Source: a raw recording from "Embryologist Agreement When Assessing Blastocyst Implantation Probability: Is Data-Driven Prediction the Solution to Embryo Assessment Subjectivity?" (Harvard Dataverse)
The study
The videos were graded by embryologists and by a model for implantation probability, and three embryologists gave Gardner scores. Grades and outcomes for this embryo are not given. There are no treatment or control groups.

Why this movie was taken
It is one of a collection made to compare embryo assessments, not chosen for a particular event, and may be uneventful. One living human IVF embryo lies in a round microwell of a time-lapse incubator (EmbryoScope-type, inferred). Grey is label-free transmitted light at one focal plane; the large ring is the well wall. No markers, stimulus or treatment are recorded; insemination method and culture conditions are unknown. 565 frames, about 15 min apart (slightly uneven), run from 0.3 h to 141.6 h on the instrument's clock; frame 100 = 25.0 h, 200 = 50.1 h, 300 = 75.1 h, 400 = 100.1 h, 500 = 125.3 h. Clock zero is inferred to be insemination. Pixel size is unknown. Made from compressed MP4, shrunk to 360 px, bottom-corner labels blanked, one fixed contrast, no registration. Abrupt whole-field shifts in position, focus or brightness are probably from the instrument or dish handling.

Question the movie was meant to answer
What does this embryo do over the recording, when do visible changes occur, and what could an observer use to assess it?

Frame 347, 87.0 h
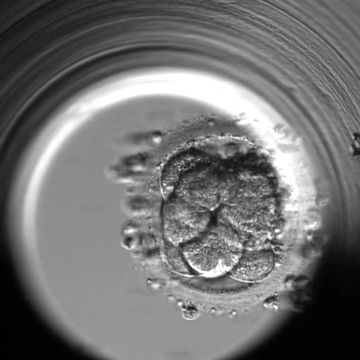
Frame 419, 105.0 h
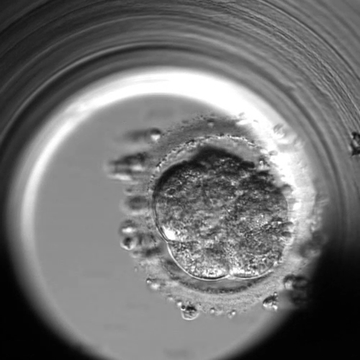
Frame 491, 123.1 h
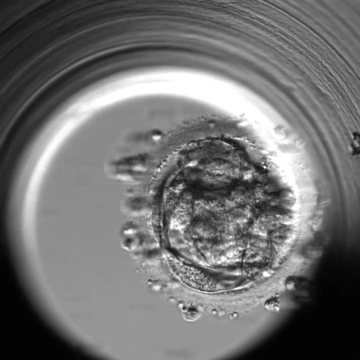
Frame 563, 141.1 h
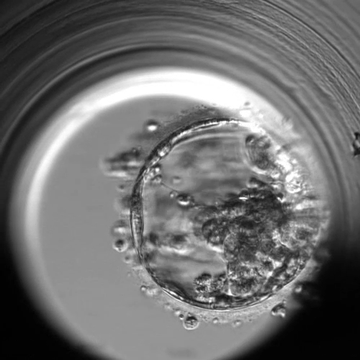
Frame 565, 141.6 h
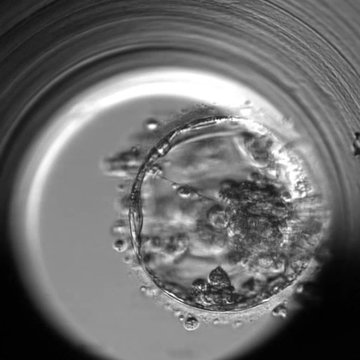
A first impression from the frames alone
A beaded strand lengthens across the expanding cavity and straightens. Seen: a thin line with small round beads joins the mass to the opposite wall at 141.1 h and is straighter and still attached at 141.6 h; the notes record its lengthening from about 139 h. Known: cytoplasmic strings occur in human blastocysts. Inference: this one was drawn out of a pre-existing contact as the cavity widened, rather than grown as a protrusion. The beads could be cargo, a tension instability of a stretched tube, or cell debris caught on it.

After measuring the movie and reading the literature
Embryo's cavity strand lengthens toward the inner cells
In one human blastocyst, a thin beaded thread stays attached to the outer wall and to the inner cells as they draw apart, and most of its newly visible length lies on the inner-cell side of the beads.

Two decisive tests could not be run: a focal stack, to show whether the strand is made or uncovered, and a repeat of the bead measurement, because the only other beaded strand (TNMD_1263) has its wall end out of focus. What follows concerns one strand in one embryo.

A thin thread joins the inner mass to the opposite wall in frames 557-565. It is in distinct frames, darker than parallel lines in 8 of 8 frames, and carries one small and one large bead. Before the gap opens, the pointed end of the mass lies beside bleb-like cells on the trophectoderm, with short bridging material (547-556). The mass then withdraws, and the thread grows from about 3 px at 139.1 h to 64 px at 141.6 h. No free tip is seen in the 9 frames. This supports the first reader's idea of a contact drawn out, over a protrusion that grew. Yet cavity widening is the smaller part: the left wall shifts a few pixels, the mass end about 47.

The small bead stays 14-18 px from the wall anchor in 7 of 7 frames, while its distance to the mass rises from 11 to 47 px; uniform stretch would put it at 40 px. The large bead is left behind by the mass after 561. Against strict fixity, distance to the automatically found outer wall creeps from 36 to 41 px, and the automatic mass front was too threshold-dependent to give a rate. So uniform stretch and net transport are disfavoured in this strand; pay-out from the mass is inferred, and uncovering of a hidden strand fits equally well. Tension and bead identity are untested.

'Straightens' is not confirmed: deviation is 2-4 px, near error, with one kink in 563.

Compression, shrinking to 360 px and a single focal plane limit the ends and bead edges to a few pixels. They could not create a line that persists over 9 frames, but the single plane could create apparent pay-out.

Bridges occur in 3 of 3 other movies (one ambiguous), beaded in 1 and thinning from a broad contact in 1. Strings are reported in about 80% of human blastocysts (PMC10366360; PMC9366165), the former with two-way vesicle movement. The record does not mention them and its paper was not available. This is an ordinary structure; what is left as new is where the length appeared in one strand.

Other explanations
1) Active filopodium (~15%): for - such projections are described in mouse blastocysts (Salas-Vidal and Lomeli, cited in PMC9366165 and PMC10366360); against - no free tip seen, 0 of 9 frames 557-565, though growth before 557 in an out-of-focus region is possible.
2) Strand already full length over or behind the mass and merely uncovered (~15% alone, and may overlap with the main reading): predicts the same bead positions; against - the mass visibly narrows to a tip on the strand in 557-561. Needs the focal stack; cannot be run.
3) Beads. Net cargo transport: not supported, net motion relative to the anchor is within error over 1.5 h, but movement between 15-min frames is invisible. Regular pearling: not supported with two unequal beads 13-15 px apart in 562-565, but two beads cannot exclude it. Attached fragment, bleb or small cell: favoured for the large bead, which came off the mass edge.
4) Artefact (~1%): frames are distinct, the line is continuous across frames and changes with the embryo.

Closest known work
Nearest: PMC10366360 (opened, passages read): 208 human embryos, 81% with cytoplasmic strings between ICM and mural trophectoderm, visible from expansion, with vesicle-like bodies moving both ways 'in all of our cases'. Same: structure, stage, bead-like bodies. Differs: one strand here shows no clear net bead transport for 1.5 h, and its elongation is measured by segment; the passages read leave origin open.
PMC9366165 (opened, passages read): 1,267 cycles, 79% with strings; suggests polar-to-mural trophectoderm migration as an origin and cites long mouse filopodia. Same: structure. Differs: no segment or bead tracking in the passages read.
Ebner 2020 and Eastick 2021/2022: known only as citations, not opened; they may already describe this.
Left as new: only the segment-wise account of where one strand lengthens.

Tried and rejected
Minimal-cost trace wandered in 563 (L/chord 1.27). Fixed-angle kymograph too blurred. Left-edge detector jumped by several px. Lower-well drift (up to -7.4 px) likely contaminated by embryo growth; upper-well shift was up to 2.2 px. Neither affects within-frame lengths. Automatic mass front: search-window floor in 559-561 and threshold-dependent later. Bead repeat in TNMD_1263: wall end out of focus. Searches on origin, collapse and filopodia gave no further paper on how strings form.

